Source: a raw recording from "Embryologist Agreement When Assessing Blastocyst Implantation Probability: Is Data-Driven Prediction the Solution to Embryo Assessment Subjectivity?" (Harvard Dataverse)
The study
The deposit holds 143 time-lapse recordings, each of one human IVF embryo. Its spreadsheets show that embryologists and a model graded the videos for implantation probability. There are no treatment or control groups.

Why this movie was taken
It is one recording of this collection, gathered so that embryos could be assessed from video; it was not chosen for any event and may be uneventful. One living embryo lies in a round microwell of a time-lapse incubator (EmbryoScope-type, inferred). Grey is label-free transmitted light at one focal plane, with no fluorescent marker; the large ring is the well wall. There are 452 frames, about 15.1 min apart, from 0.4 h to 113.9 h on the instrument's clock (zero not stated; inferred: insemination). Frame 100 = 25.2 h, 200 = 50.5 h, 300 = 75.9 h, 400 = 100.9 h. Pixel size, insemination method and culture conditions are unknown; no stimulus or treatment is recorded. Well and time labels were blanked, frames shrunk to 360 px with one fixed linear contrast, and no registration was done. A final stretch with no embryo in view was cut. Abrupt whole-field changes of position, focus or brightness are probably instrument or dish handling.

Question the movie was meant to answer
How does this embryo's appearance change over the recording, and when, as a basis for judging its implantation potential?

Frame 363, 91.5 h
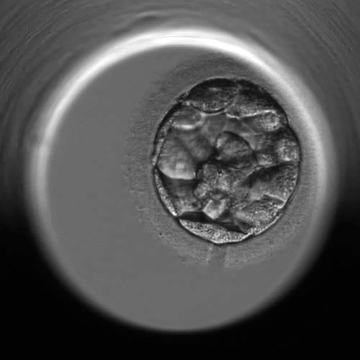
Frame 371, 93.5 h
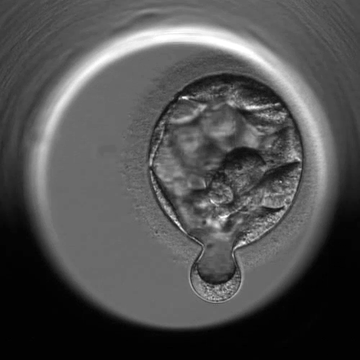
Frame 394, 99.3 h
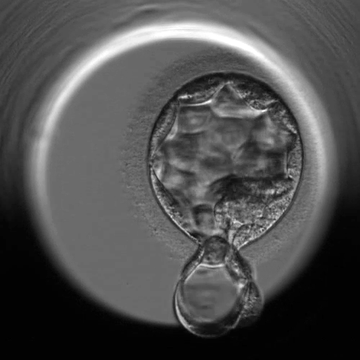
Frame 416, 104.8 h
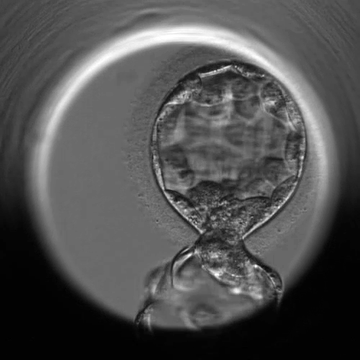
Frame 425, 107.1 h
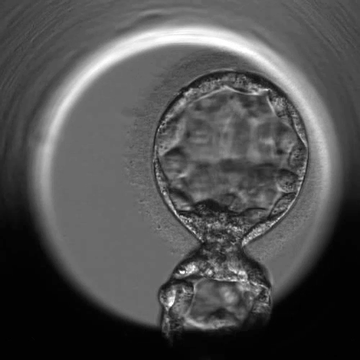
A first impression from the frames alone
The probable inner cell mass assembles beside the artificial opening. Seen: central cells at 91.0 to 94.3 h settle against the wall beside the channel by 97.5 h, form one mass at 99.3 h and enter the opening by 104.8 h. The opening was made before any cavity persisted. Inference: repeated inflation and emptying of the bulb could draw loose inner cells toward the neck, or outflow of trophectoderm could drag attached cells. The opening may therefore bias the embryonic axis rather than merely trap a mass already there. One embryo cannot exclude chance.

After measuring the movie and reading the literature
Inner cells settle beside the artificial hole
In one human embryo with an artificial hole in its shell, a nearly central clump of inner cells settled against the wall beside the hole and then squeezed into it, but one embryo cannot show whether the hole chose that side.

The claim that the hole steers the embryonic axis needs hole-to-mass angles in many opened embryos and marked cell tracks. Neither is possible here: 1 of 1 embryo with a hole, and 0 of 3 other movies show one in the frames viewed.

The movement itself is real in this embryo. A channel appears in the zona between 72.9 and 73.1 h, probably clinical assisted hatching (inferred). A clear cavity is upper left by frames 359-363, and the first bulge follows at 365-366. Traced alone, the inner cells were then almost central, 11 pixels from the zona centre (4-21), so no direction could be assigned. They were 23 pixels off centre at frame 373, 39 at 384 and 48 at 399, settling against the wall about 28 degrees from the channel. Between 403 and 416 the mass slid into the channel.

A second outline, which includes the granular wall cells, gives a different history: already 50 degrees from the channel at frame 363 (32-66), then 31 at 384 and 36 at 399, with overlapping ranges. There is no marker to say which outline is the inner cell mass. I first read this as proof that the mass was fixed beforehand; the inner-only outline goes against that.

Timing allows the hole a part. The cells moved as the bulb inflated, then again around its first collapse at 378-380, when neck cells folded inward. But growth of a cavity from the upper left would push them the same way, and in VBEF_1426, without a visible hole, an inner mass also settles at one wall. Texture measures did not show the move, so it rests on hand outlines and a partly weak cell track. One focal plane could distort the early positions, but not the passage through the channel.

The record does not mention this, and the source paper could not be read. The end state is known: after day-3 holes, 590 of 10,730 human blastocysts had the inner cell mass trapped; after day-4 holes, it lay beside the opening in 35.9% of 560. In mice, hatching site and collapse of the outside part alter its form.

I commit to ordinary settling near the hole by chance, followed by familiar incarceration (0.7). That the hole set the side remains possible (0.12-0.15). What is new is only the dated sequence in one embryo.

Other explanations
1. The hole biases the axis through bulb flow or trophectoderm traction. For: inner cells moved 11 to 23 px off centre between frames 366 and 373 as the bulb inflated, and to 39 px by 384, after its first collapse. Against: cavity was already opposite before the bulb; cavity growth from upper left would push cells the same way; final direction before incarceration is about 28-36 deg to one side, not at the hole. About 0.15.
2. Late draw only: the pole was independent of the hole, but flow carried the nearby mass into it between frames 403 and 416. Compatible with the best reading; cause of this step not tested.
3. Projection: one focal plane hides depth, so every angle could be larger in 3D, and part of the settling could be a change of depth or focus. About 0.1 for frames 363-399; unlikely for 411-418, where the mass is sharp inside the channel.
4. Mass is partly trophectoderm. No marker; about 0.05 for the whole mass, likely for some wall cells.
5. Gravity or rotation within the zona: not excluded.

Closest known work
Nearest: PMC5760060 (passages opened): human, day-3 laser holes of 25-30 um; 590 of 10,730 biopsied blastocysts (5.5%) figure-8 with ICM trapped in the hole. Same end state; the passages read give no tracking of how the ICM reached it.
PMC13025827 (opened): day-4 holes; of 560, ICM adjacent in 35.9%, through the hole or atop the bulb in 3.8%; selected transferred embryos, no angles in the passages read.
PMC11854799 (passages): review; ICM location cannot be predicted, ICM herniation at most 10%.
PMC5383253 (opened in part): mouse time-lapse, natural hatching; 59 of 74 figure-8 hatchers near the ICM; hatching site and outside collapse affect ICM form. Nearest mechanism.
PMC7015891 (passages): mouse natural hatching site relative to ICM is not random.
PMC4682972 (abstract only): figure-8 hatching and ICM splitting in mouse.
Left as new: only a dated sequence from near-central cells to incarceration in one human embryo.

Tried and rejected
My first reading, that the mass was already fixed 50 deg from the hole, was withdrawn: it depends on counting wall cells. Without them the cells are 11 px off centre and have no defined angle. Automatic texture centroid: failed in the main movie (out-of-focus trophectoderm), though right by eye in 4 of 5 control frames. Sector texture: small differences, upper right equally textured. Bulb mask: non-zero before bulging, affected by dark well edge and drift; used only for the first collapse. Chance: a random pole on a sphere lies within 50 deg in 18%, within 36 deg in about 10%; flat projected angles give 28% and 20% (arithmetic). Not a significance test: one embryo, picked because the mass was near the hole. No averaging was used.

